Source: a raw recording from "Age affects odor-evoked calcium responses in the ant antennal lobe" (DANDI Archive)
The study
The authors use volumetric two-photon imaging in living clonal raider ants (Ooceraea biroi) to ask whether odour coding in the antennal lobe differs between young, nurse-like workers (about two weeks old) and older, forager-like workers (about two months old). Ants receive five general odorants, two alarm pheromones (each at 3% or 48%) or paraffin oil solvent.

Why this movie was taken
It is one of many recordings in that collection, a solvent control in a 61-day-old worker (clonal line B; ie1-DsRed, ObirOrco-QF2, 15xQUAS-GCaMP6s). GCaMP6s reports calcium in Orco-positive olfactory sensory axons in the glomeruli of the right antennal lobe. Paraffin oil alone was triggered from 2.4 to 7.4 s. Top row: mean of 4 planes 25-70 µm deep; bottom: mean of 4 planes 85-130 µm deep. Left: fluorescence; right: dF/F against the first 3 volumes (dark grey none, brighter a rise, black a fall). 40 volumes, 1.21 s apart, 0-47.18 s; 0.385 µm per pixel. Up is lateral and right anterior, though the picture may be rotated or mirrored. Only 8 of 33 planes are used, aligned in x and y; depth motion and bleaching are uncorrected and can cause mottling or dimming.

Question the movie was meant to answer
Does fluorescence in the antennal lobe change around the paraffin oil stimulus, and if so where, when and in what direction?

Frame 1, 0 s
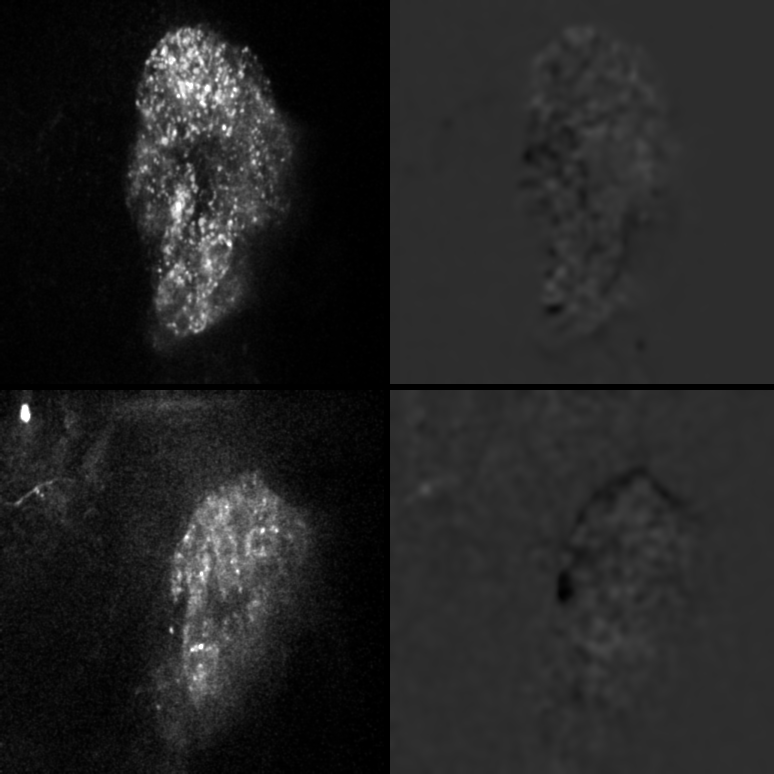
Orco-positive olfactory sensory neurons carry odour information from the antenna into the right antennal lobe, where their axon terminals form glomeruli. In insects generally, neurons expressing the same receptor converge on the same glomerulus, so an odour appears as a pattern of active glomeruli. When spikes invade the terminals, voltage-gated channels admit calcium, which supports transmitter release and brightens GCaMP6s; because the stimulus lasts 5 s, a sustained response would span several volumes. Paraffin oil, triggered at 2.4 s, tests whether solvent, airflow or handling alone drives these axons in an older worker.

The axons are still unstimulated. Their resting GCaMP6s signal fills the superficial lobe with dense puncta, probably terminals and varicosities, and some outline rounded, glomerulus-like territories; a dim central zone probably holds fewer labelled terminals. The deeper lobe is fainter and coarser, partly because light scatters with depth, but terminals in its lateral part already form an open ring roughly 12 µm across around a dim core. Most of the lobe sits near zero dF/F, as expected because this volume belongs to its own baseline. The dark arc along the deep lobe's lateral border and the dark spot on its edge probably reflect slight tissue movement between baseline volumes, since they trace the margin, although a local calcium difference at the spot cannot be excluded.

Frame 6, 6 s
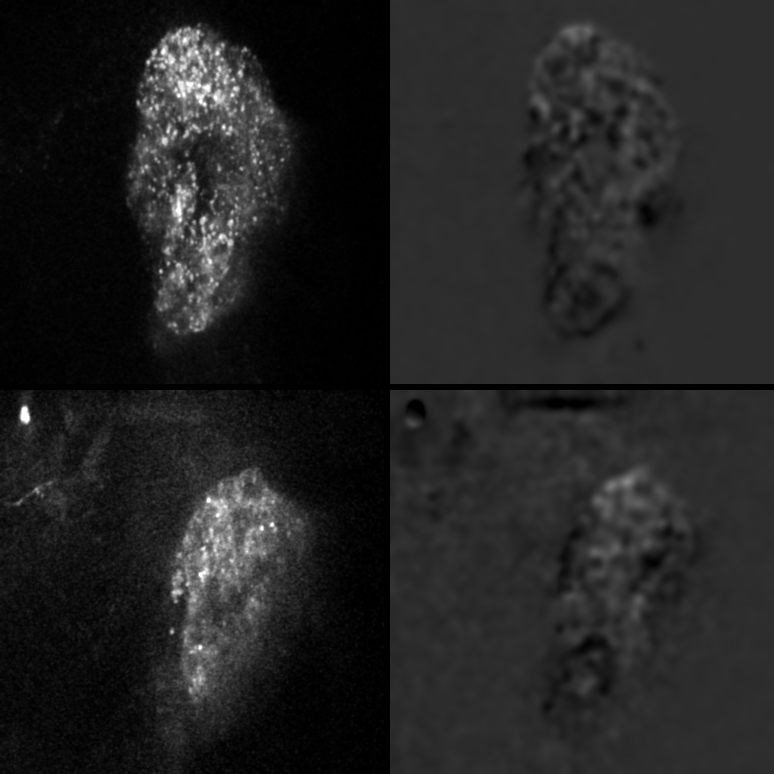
The paraffin oil has been on for about 3.6 s, yet the sensory axons show no clear glomerular calcium response. Instead, the brain is probably shifting in depth, carrying different terminals into and out of the sampled planes. In the superficial lobe, rises and falls lie side by side, and the medial end now has a dark ring and core where terminals outlined a rounded territory at rest. A patch on the anterior margin brightened at about 4 s beside a dark one, then turned dark by 6 s, a reversal easier to explain by displacement than by slow GCaMP6s decay.

The lateral deep lobe is the best candidate for a real rise: its terminals brightened by 5 s and remain modestly brighter. However, the bright body and band outside the lobe changed over the same seconds, so movement probably contributes. Weak activation by solvent or airflow remains possible; a signal confined to one glomerulus that decays after 7.4 s would support it.

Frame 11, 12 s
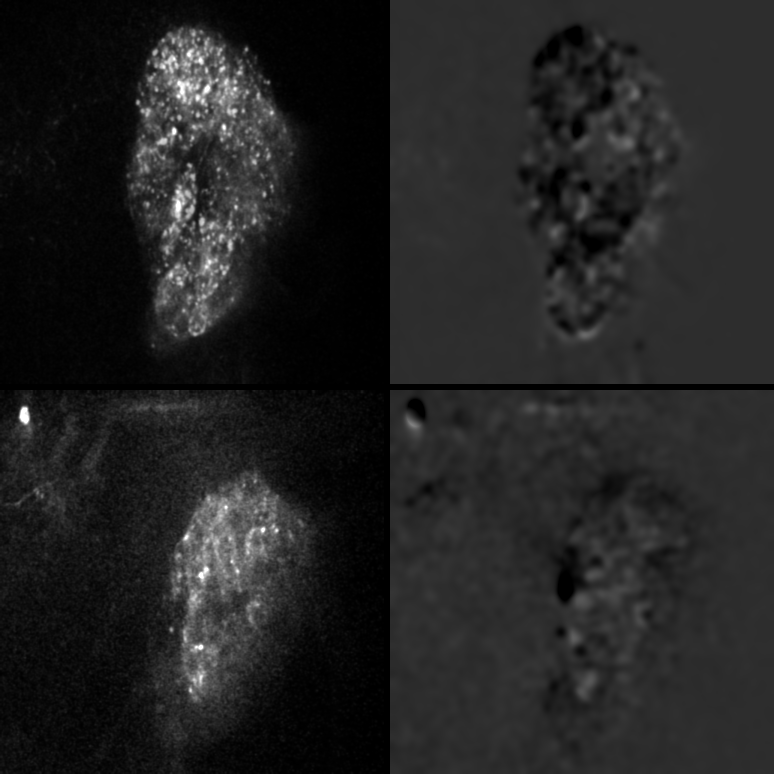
The sensory axons still give no clear glomerular response to paraffin oil, and by 12 s the main event is probably an abrupt shift of the brain. The superficial lobe is close to baseline at 10-11 s, with its medial end slightly dim, then breaks into strong adjacent rises and falls within one volume. Its terminals are also rearranged: the dim central zone narrows, new rounded outlines appear medially, and the dark anterior spot vanishes. In the posterior-central part, a compact bright cluster becomes an oval with an outline, and its anterior edge jumps to about 30% above baseline. Falls this fast and widespread are hard to attribute to calcium clearance or bleaching; muscle contraction or haemolymph movement could have displaced the tissue.

The lateral deep lobe's mean rise, about 11-13% at 5-7 s, fades after stimulus offset, is gone by 11 s and is slightly negative at 12 s. That timing fits weak activation, but the rise is broad and strongest along the lateral margin rather than confined to one glomerulus. The superficial terminals also held a slightly different arrangement from 5 to 10 s, so movement remains the likelier cause. A cluster of terminals on the deep posterior margin also dims from about 8-9 s, reaching 30% below baseline by 12 s, probably by leaving the sampled planes.

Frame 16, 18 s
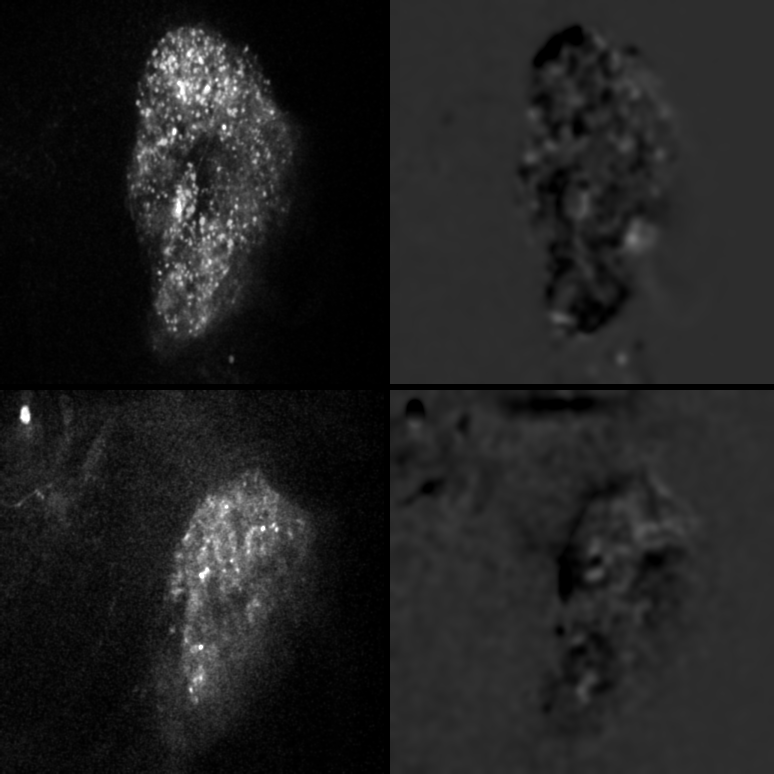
The sensory axons still show no clear glomerular response to paraffin oil, and the brain probably keeps moving several seconds after the stimulus ended. The tissue band lateral to the deep lobe fades or disappears and returns between successive volumes, at 13, 16 and 18 s versus 15 and 17 s, which suggests repeated small displacements, perhaps from muscle contraction or haemolymph pulses sampled too slowly to follow.

Deep terminals brighten modestly in mid-lobe at 15 s, and the lateral ring around its dim core stands out in dF/F at 15-16 s. The ring was already present at rest, so this is a change of contrast rather than a newly active glomerulus. At 17-18 s the lateral and anterior terminals rise locally beside a dark lateral margin, but the lateral lobe as a whole only regains its resting brightness. This partial return about 10 s after offset shows that local rises occur without a stimulus, yet it is smaller than the earlier lateral rise and weakens the solvent interpretation only slightly.

The superficial lobe stays mostly below baseline. At 18 s its medial end loses its rounded outline and darkens, the dim central zone widens, and a patch on the anterior margin brightens within one volume. Spontaneous activity could light such a patch, but the simultaneous rearrangement and its dim resting signal favour displacement. The posterior deep terminals remain dim.

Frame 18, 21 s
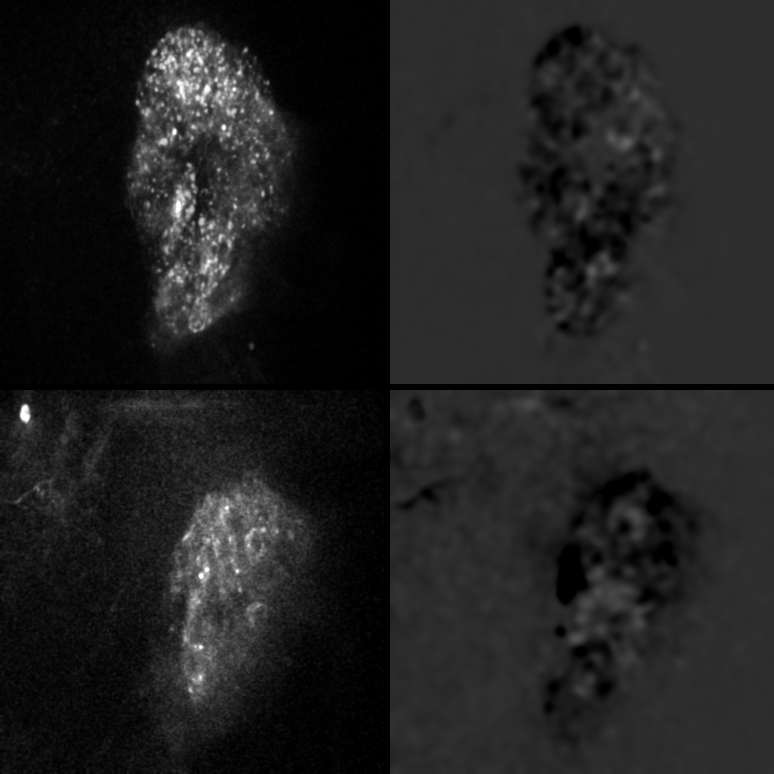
The sampled glomeruli probably keep changing as the brain shifts in depth, and about 13 s after stimulus offset the sensory axons still show no convincing odour-like response. The superficial lobe's anterior patch is gone by 19 s, one volume after it appeared. GCaMP6s can clear a brief transient in about that time, so the speed alone does not exclude a spontaneous burst; the terminals rearranging beside it favour displacement. The medial end regains small rounded outlines by 21 s, beside a local rise where terminals probably re-entered the planes.

The deep lobe changes more: its lateral and anterior rim darkens progressively, the posterior dark zone enlarges, and mid-lobe terminals brighten modestly. The ring in the lateral part, visible in fluorescence since rest, now stands out in dF/F because its surroundings darken. In honeybee workers, sensory axon branches are mainly restricted to the outer regions of glomeruli (PMC4148592), so this may be a glomerulus cut through its middle rather than one becoming active. The band outside the lobe returns at 19 s and persists at 21 s, suggesting a briefly steadier position rather than continued alternation.

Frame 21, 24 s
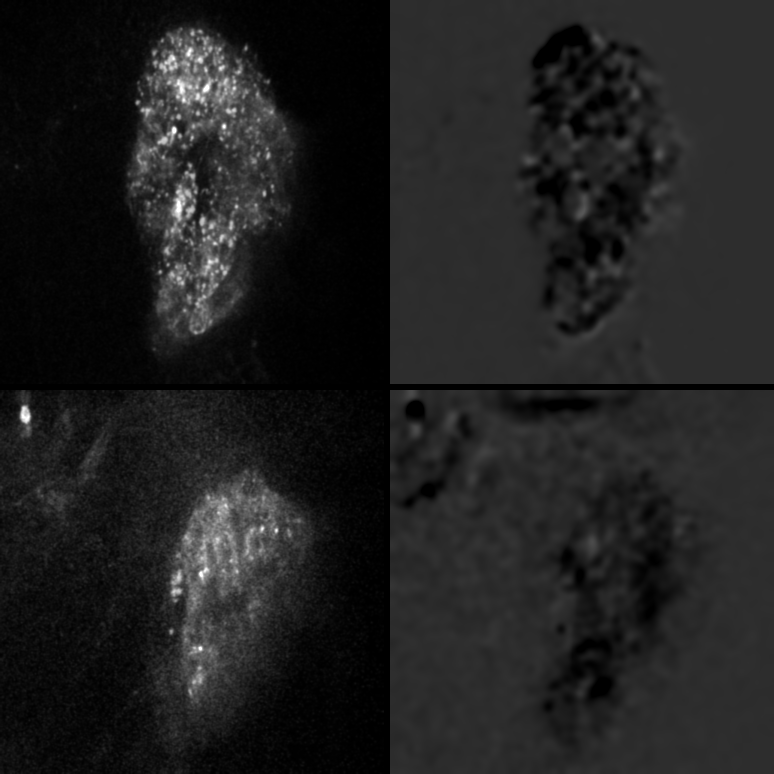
The brain probably shifts in depth again after holding fairly still until 22 s, and the deep lobe moves back toward its resting position. The posterior terminals that had been dim since about 8-9 s begin to reappear at 23 s and form bright puncta along the margin by 24 s, close to their resting brightness. Their return supports the view that they had left the sampled planes rather than lost calcium. The lateral rim recovers by 24 s, while the mid-lobe rise disappears between 22 and 23 s and falls to about 14% below baseline, further than the end of a calcium transient alone would carry it. The ring in the lateral lobe loses its dF/F contrast but keeps its outline in fluorescence, so the contrast change gives no evidence that its glomerulus was activated. The band outside the lobe vanishes by 24 s, as expected if non-olfactory tissue moved too.

The superficial lobe instead moves further from baseline, darkening most at its lateral end. Because the two depths diverge, the tissue may be tilting or deforming, or moving during the volume scan. No odour-like glomerular response appears about 17 s after offset.

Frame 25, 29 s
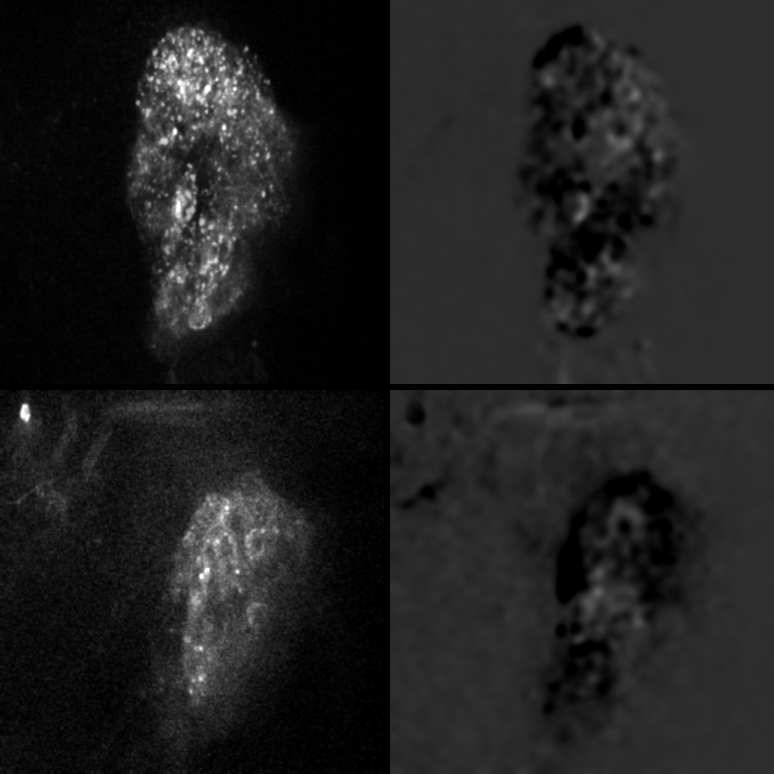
The brain probably swings back to a depth it occupied earlier, so the deep lobe again presents the section seen around 21 s. The posterior terminals that had just returned vanish within one volume at 25 s and stay missing, while the lateral rim darkens at 25 s, holds at about that level and darkens further by 29 s. Mid-lobe terminals brighten from 27 s, and the lateral ring regains its dF/F contrast around the dim core, now with a fainter arc in mid-lobe. These may be the labelled outer layers of two glomeruli cut through their middles. Recurrence of the same rises and losses together favours displacement over activation.

The tissue outside the lobe agrees in part: its band reappears at 25 s as the posterior terminals vanish, then stays at about the same strength to 29 s, even though the rim goes on changing.

In the superficial lobe, anterior terminals recover to or slightly above baseline while a medial zone darkens, consistent with tilt or deformation. About 22 s after offset, no odour-like response is evident.

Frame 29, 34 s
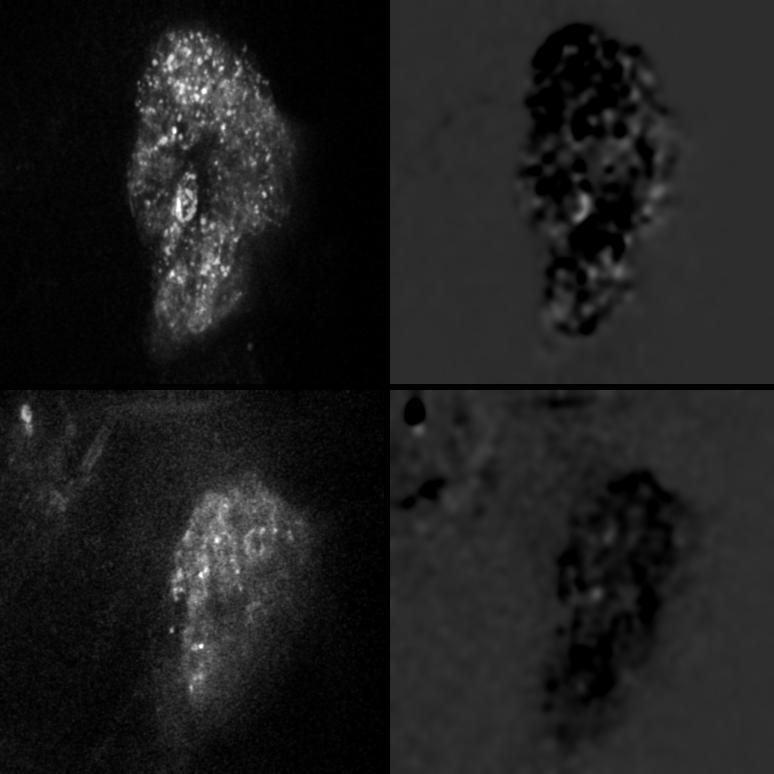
The brain probably holds nearly still until 31 s, then shifts in depth between 31 and 33 s, partly repeating the 23-24 s movement. The deep lobe's mid-lobe rise mostly collapses within one volume to below baseline, further than the end of a calcium transient alone would carry it, and the band outside the lobe disappears with it, returning only faintly by 34 s. Some posterior terminals re-enter the planes as bright puncta by 34 s. The return is incomplete: the anterior and medial deep terminals stay below baseline, and the lateral ring remains visible in fluorescence even though its rise fades.

The superficial lobe moves further from baseline than at any earlier time as the deep posterior edge recovers. Its mean falls from about 10% to 18% below rest and its lateral third to 25% below, which supports tilt or uneven deformation. In its posterior-central part, the oval that took shape at 12 s, probably a glomerulus, gains a sharper outline. Its anterior edge, already raised since that rearrangement, climbs from about 40% to 65% above baseline in step with the sharper outline, so a cleaner section explains it better than new activity. About 27 s after offset, no odour-like response is evident.

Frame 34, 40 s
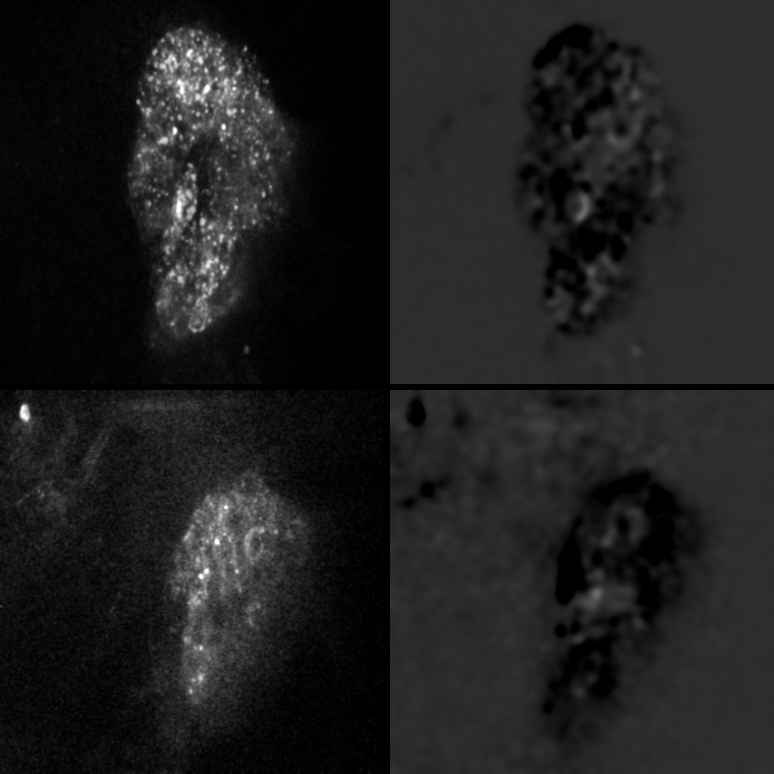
The brain probably drifts back over several seconds toward the depth seen near 21 and 29 s, so the sensory terminals change without a convincing odour-like response about 33 s after offset. In the deep lobe, the posterior terminals fade again from 35 s and the dark rim spreads from 36 s. Mid-lobe terminals brighten by 39-40 s as the lateral ring regains its dim core in dF/F. This third recurrence again favours shifting sections through the same glomeruli over activation.

Tissue outside the lobe moves less consistently: its band vanishes at 39 s and returns at 40 s while the rim stays dark, so the two tissues probably move partly independently.

The superficial lobe partly recovers, especially laterally and anteriorly. A brief bright-dark pair on its anterior-medial margin at 36 s is probably a jolt. The oval's edge stays about 45-55% above baseline as its outline softens. Sustained spontaneous activity there remains possible, but the edge first brightened in a single step after the stimulus, as the whole superficial lobe rearranged, which fits a lasting change of section better than activity or a solvent response.

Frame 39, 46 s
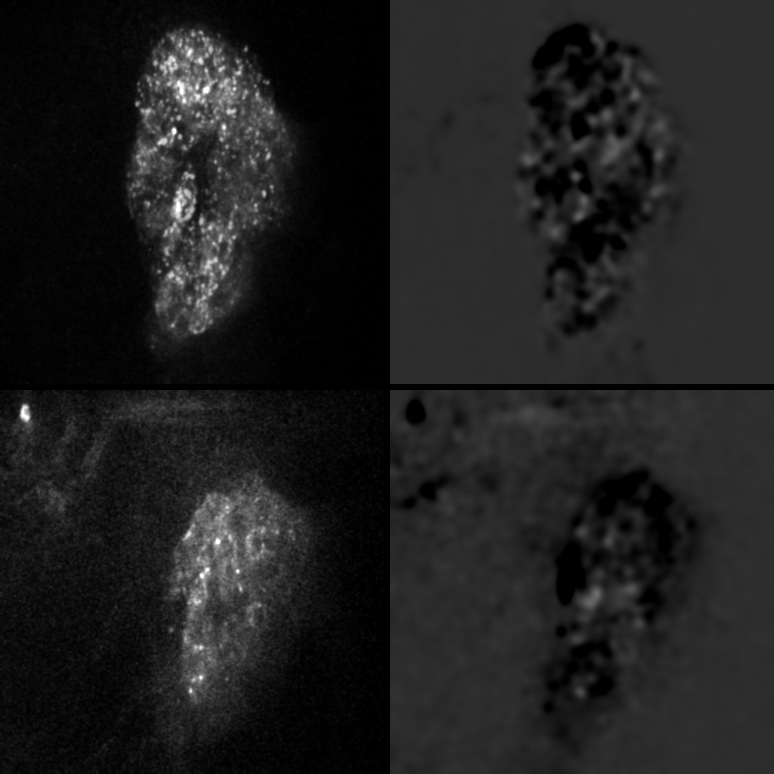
The brain probably shifts again between 42 and 44 s, then partly returns, while the sensory axons show no odour-like response about 39 s after offset. The superficial lobe's medial margin gains a thin bright arc just outside a dark edge at 42-44 s that is gone by 45 s, as expected if the boundary moved briefly outward.

In the deep lobe, the lateral ring loses its dF/F contrast at 44 s as its surroundings darken, although its outline stays clear in fluorescence, while the medial terminals recover toward baseline. Both changes partly reverse by 46 s, suggesting tilt or deformation. The mid-lobe rise holds, and the posterior terminals remain missing.

The superficial oval keeps a sharp outline while its bright edge fluctuates between about 35% and 55% above baseline without a lasting fall, as expected if a changed section persists with small movements. The lateral superficial terminals remain below baseline; bleaching may contribute, but the patchiness favours displacement. Fluorescence therefore changes repeatedly, without a convincing paraffin-evoked calcium signal; a weak one could still be masked by movement.

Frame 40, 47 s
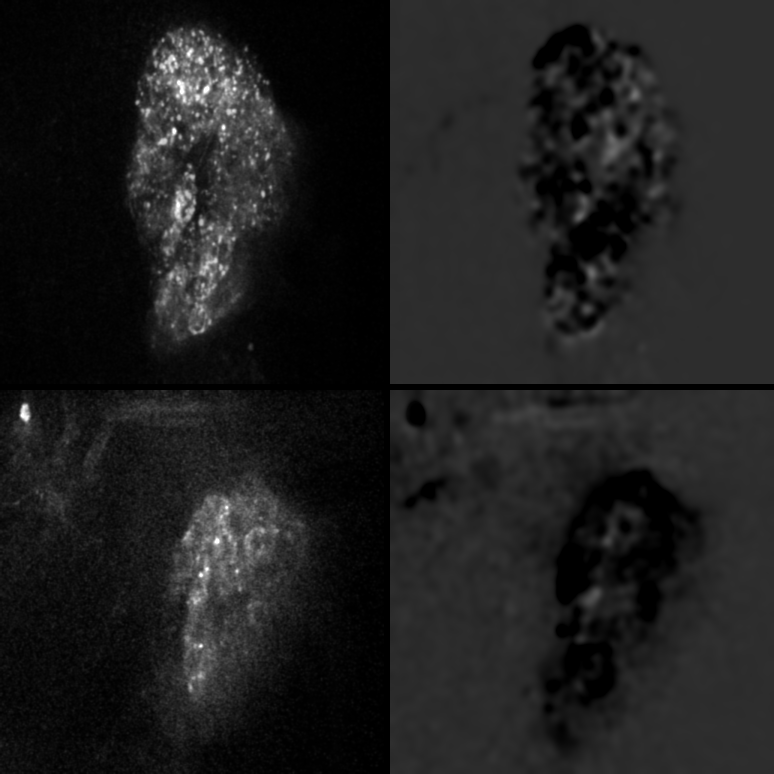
The brain probably shifts in depth once more in this last volume, about 40 s after paraffin offset, with no odour-like response from the sensory axons. Within 1.2 s, the deep lobe's mean falls from about 15% to 23% below rest as its dark patches merge into a nearly continuous lateral, anterior and posterior rim. Its medial terminals dim again and the mid-lobe rise shrinks to a small posterior patch. The lateral ring stands out in dF/F against the darker surroundings, but its fluorescence is no stronger relative to its core, so nothing points to activation of that glomerulus. Bleaching would not act this abruptly.

The superficial lobe shifts too: its medial end dims along the anterior side, a small rounded outline sharpens at its tip, and a faint bright arc reappears just beyond that edge. Tissue lateral to the deep lobe gains paired bright and dark stripes, as expected from displacement.

Overall, fluorescence changes repeatedly in both directions, but without a convincing link to the solvent; a weak early lateral response remains unresolved.

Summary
Olfactory sensory neurons carry odour signals from the antenna to terminals in antennal-lobe glomeruli. There, spike-driven calcium entry supports transmitter release and brightens GCaMP6s. At 0 s the resting terminals filled the superficial lobe with puncta, while the deeper lobe was fainter and already held a ring around a dim core. During paraffin oil (2.4-7.4 s) the superficial lobe showed adjacent rises and falls. The lateral deep lobe brightened by 11-13% on average at 5-7 s and was back to baseline by 11 s, without a glomerular boundary. The superficial terminals then rearranged abruptly at 12 s and mostly kept the new arrangement until 31 s, before a larger excursion at 33-34 s.

Changes continued long after the stimulus, probably because the brain shifted and tilted. Posterior deep terminals dimmed from about 8-9 s, reappeared at 23-24 s, vanished at 25 s, partly returned by 34 s and faded again from 35 s. The deep ring stayed visible in fluorescence throughout and stood out in dF/F whenever its surroundings darkened. By the end the superficial lobe averaged about 14% and the deep lobe about 23% below rest. Bleaching may have added to this, but much of the superficial loss came in steps, and two other recordings of this ant ended no more than about 6% below rest.

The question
Partly answered. Fluorescence changes in both directions, but no clear, glomerulus-specific rise is tied to paraffin oil. The best candidate is the lateral deep rise from 5 to about 10 s. Its timing fits weak activation, but it was strongest along the margin, tissue outside the lobe changed too, and the superficial terminals held a shifted arrangement over the same seconds. In a solvent control from another ant, the same region averaged 6-9% above baseline at 2-5 s, already raised as the stimulus was triggered, so rises of nearly this size need not be evoked. The lateral deep lobe regained its resting brightness at 17-18 s, but without a comparable rise. Most larger changes came after offset: the superficial rearrangement at 12 s, the superficial dimming at 24 and 34 s and the dark deep rim at 47 s. These favour displacement over odour signalling. A weak response cannot be excluded, because depth motion is uncorrected, only 8 planes are shown and this is a single trial.

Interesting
1. The deep lateral ring, roughly 12 µm across and present from the first volume to the last, may be a glomerulus whose sensory terminals occupy mainly its outer layer, as in honeybee workers (PMC4148592). Moderate confidence. Its dim core was 16-32% brighter at 5-10 s, which could be weak activity or a shifted section. Dense z-stacks of the same lobe, with synaptic and projection-neuron labels, could show whether the core holds other neurites.

2. Deep sections resembling one another return near 21, 29 and 40 s, while superficial and deep regions often change differently. Muscle contraction or haemolymph flow might deform the brain. Confidence in movement is fairly high, but low for its cause and any rhythm. Faster imaging with a calcium-insensitive label, alongside recordings of muscle and heart activity, could test this.

3. The posterior-central superficial oval takes shape within one volume at 12 s. Its anterior edge jumps by about 30%, climbs to about 65% above baseline at 34 s and is still about 45% above at 47 s. It could be a spontaneously active glomerulus, but a lasting change of section is likelier, because the whole superficial lobe rearranged at the same moment. Low confidence in activity. Ratiometric imaging, repeated without stimulation and after silencing antennal input, could separate these.

